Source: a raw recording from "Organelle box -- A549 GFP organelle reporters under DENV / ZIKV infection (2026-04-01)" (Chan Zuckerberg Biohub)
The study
Live A549 human lung adenocarcinoma cells, each well carrying one GFP-tagged organelle marker (SEC61B, TOMM20, EEA1 or CLTA), were imaged in 3D every 6 hours on a spinning-disk confocal. Two replicate wells each were left uninfected, or infected with Dengue or Zika virus. The collection allows organelles and cell form to be compared across these conditions over time.

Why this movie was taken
It is one of 17 Dengue fields with the EEA1 marker (wells C3 and C4); this one is from well C3. It was not chosen for what it shows and may be uneventful. Left panel: GFP-EEA1, marking early endosomes, as a maximum projection that may not span the full cell depth (gamma 0.7, fixed contrast, brightest parts can saturate). Right panel: label-free phase of the same field, one plane. Scale 0.352 µm per pixel. There are only 4 frames, at 0, 6, 12 and 18 h after the first; filming began a few hours after virus was added, exact delay and dose not given. No channel reports which cells are infected. Cells can move, divide or detach unseen between frames. Bleaching, drift and focus are uncorrected.

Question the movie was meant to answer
In a well given Dengue virus, do the EEA1 signal and the number, shape or arrangement of the cells change over 18 h, and if so how?

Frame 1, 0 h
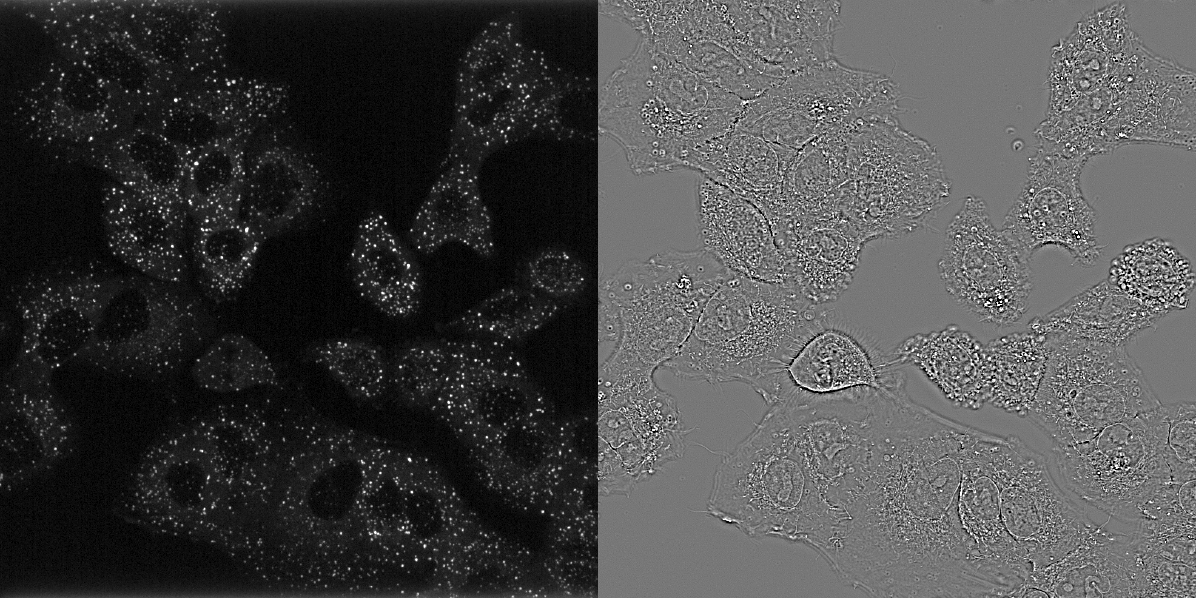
These A549 cells are lung epithelial cells that constantly take up membrane and cargo, and EEA1 marks the first sorting station on that route. EEA1 is recruited to early endosomes by Rab5 and the lipid PI3P, and it tethers incoming vesicles so they can fuse. Cargo is then recycled to the surface or sent toward lysosomes. In other work on single particles in monkey kidney cells, dengue virus enters through clathrin-coated pits, passes through Rab5 early endosomes and fuses mostly from late endosomes, nearly always within 17 minutes (PMC2592694). The virus then replicates on ER membranes. A few hours after virus addition, first-round entry is probably mostly over, so the movie asks mainly whether later infection remodels endosomes or harms cells.

At the start, the endosomal system looks dispersed and intact: cells hold many separate EEA1 puncta throughout the cytoplasm, over a faint haze that is probably unbound cytosolic EEA1, with nuclei largely excluded. Puncta brightness differs between neighbours, which could reflect reporter level or cell thickness as easily as infection.

Most cells lie flat in cohesive islands that cover roughly three quarters of the field. One cell near the centre has contracted on thin retraction fibres and is probably in metaphase: a dense plate crosses its middle in phase, the EEA1 haze fills the rest of the cell and thins only along that plate, as expected if condensed chromosomes exclude it after the nuclear envelope has broken down. A few others are compact and coarsely granular, possibly stressed. Nothing here identifies infected cells.

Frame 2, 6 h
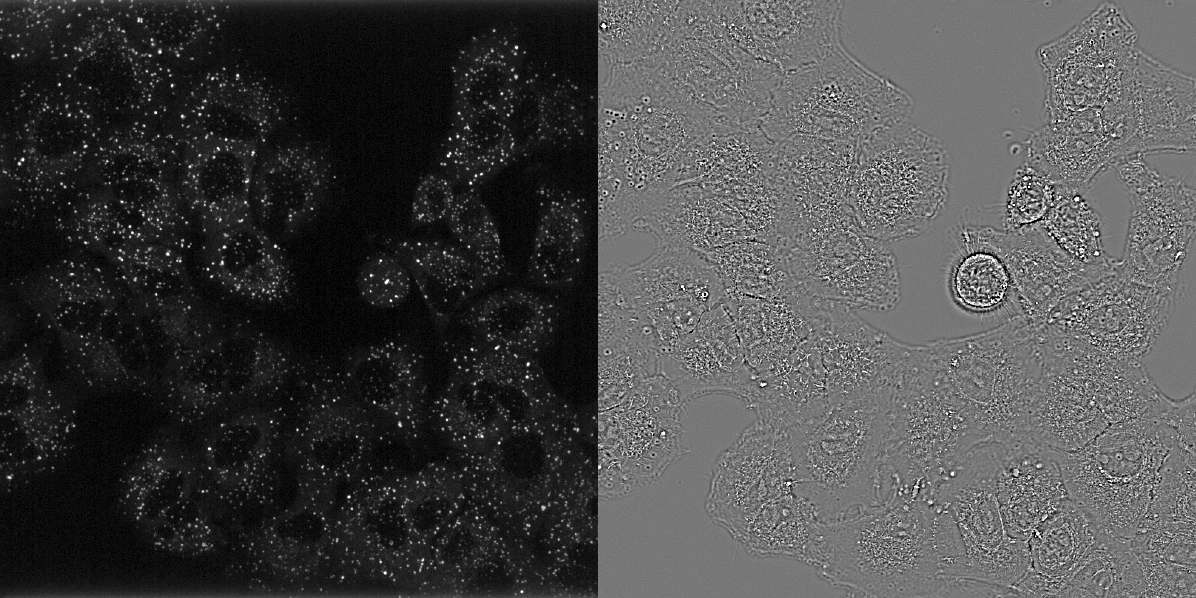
The A549 layer is still expanding: over these 6 h, cells have spread or moved into the open strip between the central and lower islands, joining them into a nearly continuous sheet, and cover rises from about 77 to 84% of the field. Division probably contributes. Where the cell with the chromosome-like plate stood, two flat cells now share a fresh border, as expected if it divided and its daughters respread, though the split itself was not seen.

One cell beside the remaining gap is now spherical, about 18 µm across and held by fine retraction fibres, probably in mitosis. Its diffuse EEA1 haze fills the cell without a clear nuclear void, as expected once the nuclear envelope breaks down. Its puncta are about as densely packed and as large as those in flat neighbours, with only a few brighter ones, so its early endosomes persist through rounding without obvious wholesale fusion. Two small compact neighbours nearby could be recent daughters, though no division was seen.

Elsewhere, early endosomes remain separate, dispersed puncta outside nuclei, at an unchanged density per cell area. Typical puncta are about 7% dimmer, a dip small enough to come from focus, bleaching or flatter cells. The compact granular cells noted earlier as possibly stressed have given way to flat cells at that site, which weakens that reading, since they may have respread or moved. Nothing here suggests widespread virus-induced damage yet.

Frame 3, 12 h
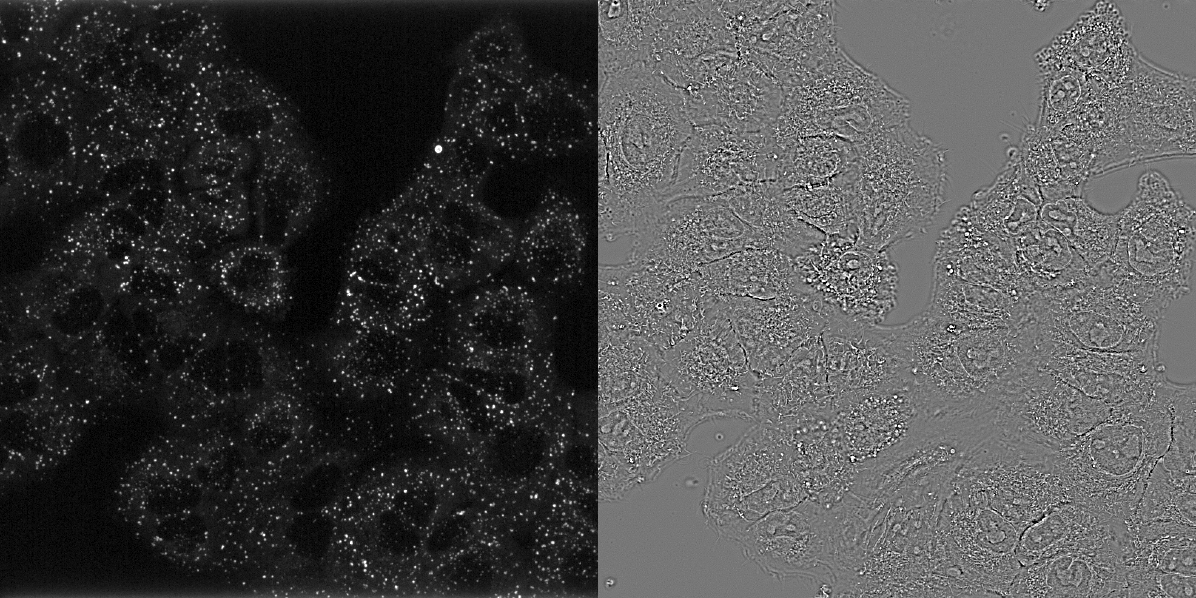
Cells keep dividing and respreading. In the central island, a place held at 6 h by one cell with a single large nucleus now holds two small cells pressed together across a sharp straight border. Each is rich in EEA1 haze, has only a small, narrow nuclear void, and gathers endosomes against the shared border. They are probably daughters late in cytokinesis; in other work, Rab5 is found at the cytokinetic bridge and helps the final cut (PMC6679584).

Beside the gap, the spherical cell and its two compact neighbours are gone as such, and flat cells occupy the site and push the sheet's margin into the open substrate. Two adjacent nuclei there flank a row of bright, partly elongated EEA1 structures, probably endosomes gathered between two daughters. This favours mitosis for the rounded cell, although the division itself fell between frames. Clear nuclear voids there fit rebuilt nuclear envelopes.

Across the gap, a previously flatter cell has become compact and granular, its endosomes concentrated around a still visible nucleus. Another granular cell lies in the lower sheet, and one at the tip of the upper right group has turned granular with a beaded edge. They could be loosening, stressed or about to divide, and infection cannot be assigned. Most endosomes elsewhere remain small and dispersed. One isolated, roughly 3 µm bright body at a cell margin may be an enlarged endosome or a fluorescent fragment. Growth and spreading still outweigh any visible damage.

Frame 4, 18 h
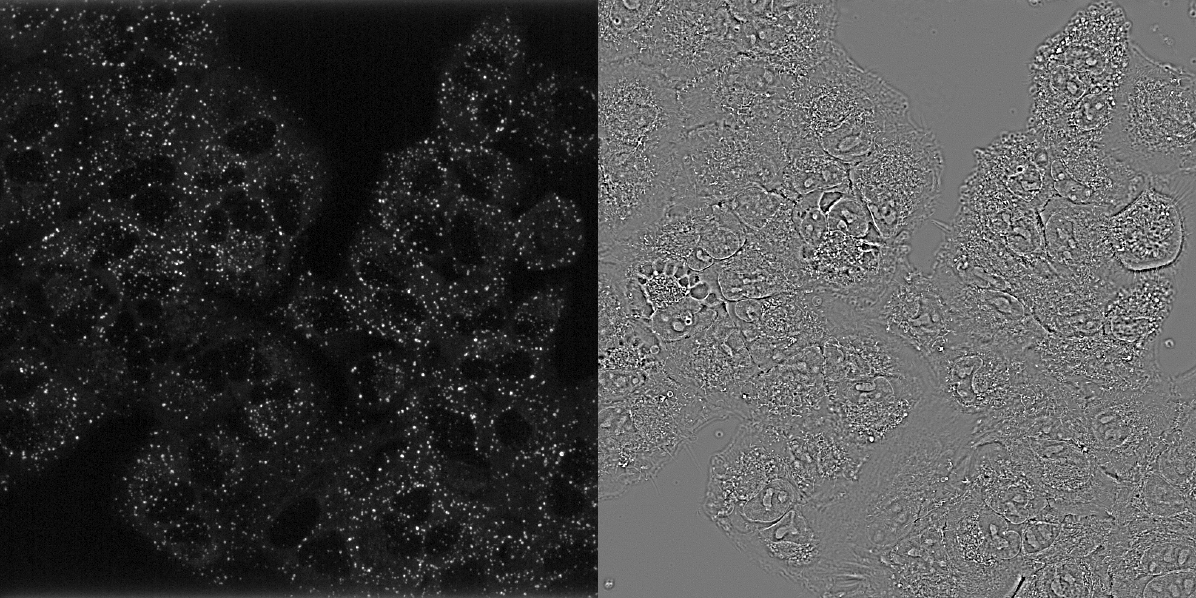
The A549 layer keeps growing and packing, but a few cells now look locally disturbed. Nuclei lie closer together across the sheet, and the strip of open substrate has narrowed as the right-hand cells advance into it: they now meet the central island along the lower part, where some 7 µm of bare substrate remained at 12 h.

A compact granular cell still lies on the island side of the gap, probably the one seen at 12 h, now with small endosomes crowded over the granular part. It is capped by two rounded profiles, each holding nucleoli, with a lens-shaped clear space beside them. These may be its own displaced nucleus and a neighbour's, or two cells squeezed against it. On the left, another cell has a contracted, granular patch of cytoplasm ringed by clear bubble-like spaces roughly 3 to 6 µm wide, beside a nucleus that looks intact. These could be vacuoles, blebs or gaps left by retraction, and no obvious EEA1 rims mark them as enlarged early endosomes. The granular cell at the upper right tip has stayed attached. A once-flat cell at the right edge has thickened and rounded, with EEA1 haze across it and no clear nuclear void, so it is probably entering mitosis.

Elsewhere, EEA1 puncta stay small and dispersed. The row between the paired nuclei has broken up, and the large bright body is gone, so neither was lasting remodelling. Over 18 h, this field shows growth with scattered, possibly stressed cells, not a uniform endosomal response. Uninfected fields of the same experiment also hold rounded and coarsely granular cells, so these shapes alone cannot be blamed on dengue.

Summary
Early endosomes receive cargo from the surface. Rab5 and PI3P recruit EEA1, which tethers incoming vesicles for fusion before cargo is recycled or sent toward lysosomes. Dengue is known to pass through this route, fusing mostly from late endosomes within minutes (PMC2592694), and then replicate on ER membranes, so first-round entry was probably largely over when filming began.

At 0 h, A549 cells formed islands with dispersed EEA1 puncta outside their nuclei, and one contracted cell was probably in metaphase. By 6 h, cells had joined the central and lower islands, two flat cells lay where the metaphase-like cell had been, and another rounded cell, probably mitotic, held diffuse EEA1 without a nuclear void. At 12 h, flat cells occupied that site with bright EEA1 structures between two nuclei, and a second pair in the central island gathered endosomes along a new border. Both fit recent divisions that were not themselves seen. A few cells had turned granular. By 18 h, the layer was denser, granular cells remained, one cell was ringed by clear spaces, and a right-edge cell had rounded. Most endosomes stayed small and dispersed.

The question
The movie answers partly. The cells' arrangement clearly changes: cover rises from about 77% of the field at 0 h to 84, 88 and 89%, turning islands into a nearly continuous sheet. Division probably adds cells, though migration cannot be separated. A few cells change shape, most notably at 12 and 18 h. EEA1 shows no field-wide clustering, swelling or loss: puncta per cell area stay within 5% (57 to 60 per 1000 µm²), their size is steady, and a 7% dip in brightness at 6 h partly recovers. Whether dengue caused any change is not answered, because nothing marks infected cells. Two uninfected fields also close their gaps and contain rounded and granular cells, so most of what is seen here is ordinary growth; 18 h may also be too early for overt damage.

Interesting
1. EEA1 puncta per cell area rise about 5% here and between −1 and +10% in three other dengue fields, but 18 and 25% in two uninfected fields, whose cover also rises more (20 to 25 percentage points against 9 to 15). Infection could slow growth or endosome accumulation, but starting density and well differences could do the same. Low confidence, from six fields in four wells. Test: all fields, normalised to nuclear counts, with viral antigen staining.

2. The cell ringed by clear spaces at 18 h shows no obvious EEA1 rims around them. They could be late endosomal or macropinocytic vacuoles, blebs, or retraction gaps. A similar packed cluster of spaces appears in another field of this well at 18 h and was not noticed in two uninfected fields, too few to compare rates. Their presence is fairly certain, their identity is not. Test: LAMP1 and plasma-membrane labels, fluid-phase dextran, and viral antigen staining afterwards.

3. In both probable daughter pairs at 12 h, endosomes gather along or between the new cells. In other work Rab5 sits at the cytokinetic bridge and supports abscission (PMC6679584), so this could be delivery to the division site, or simple crowding between respreading nuclei. Moderate confidence in the pattern, low in its meaning. Test: film with a DNA dye and a midbody marker every few minutes.

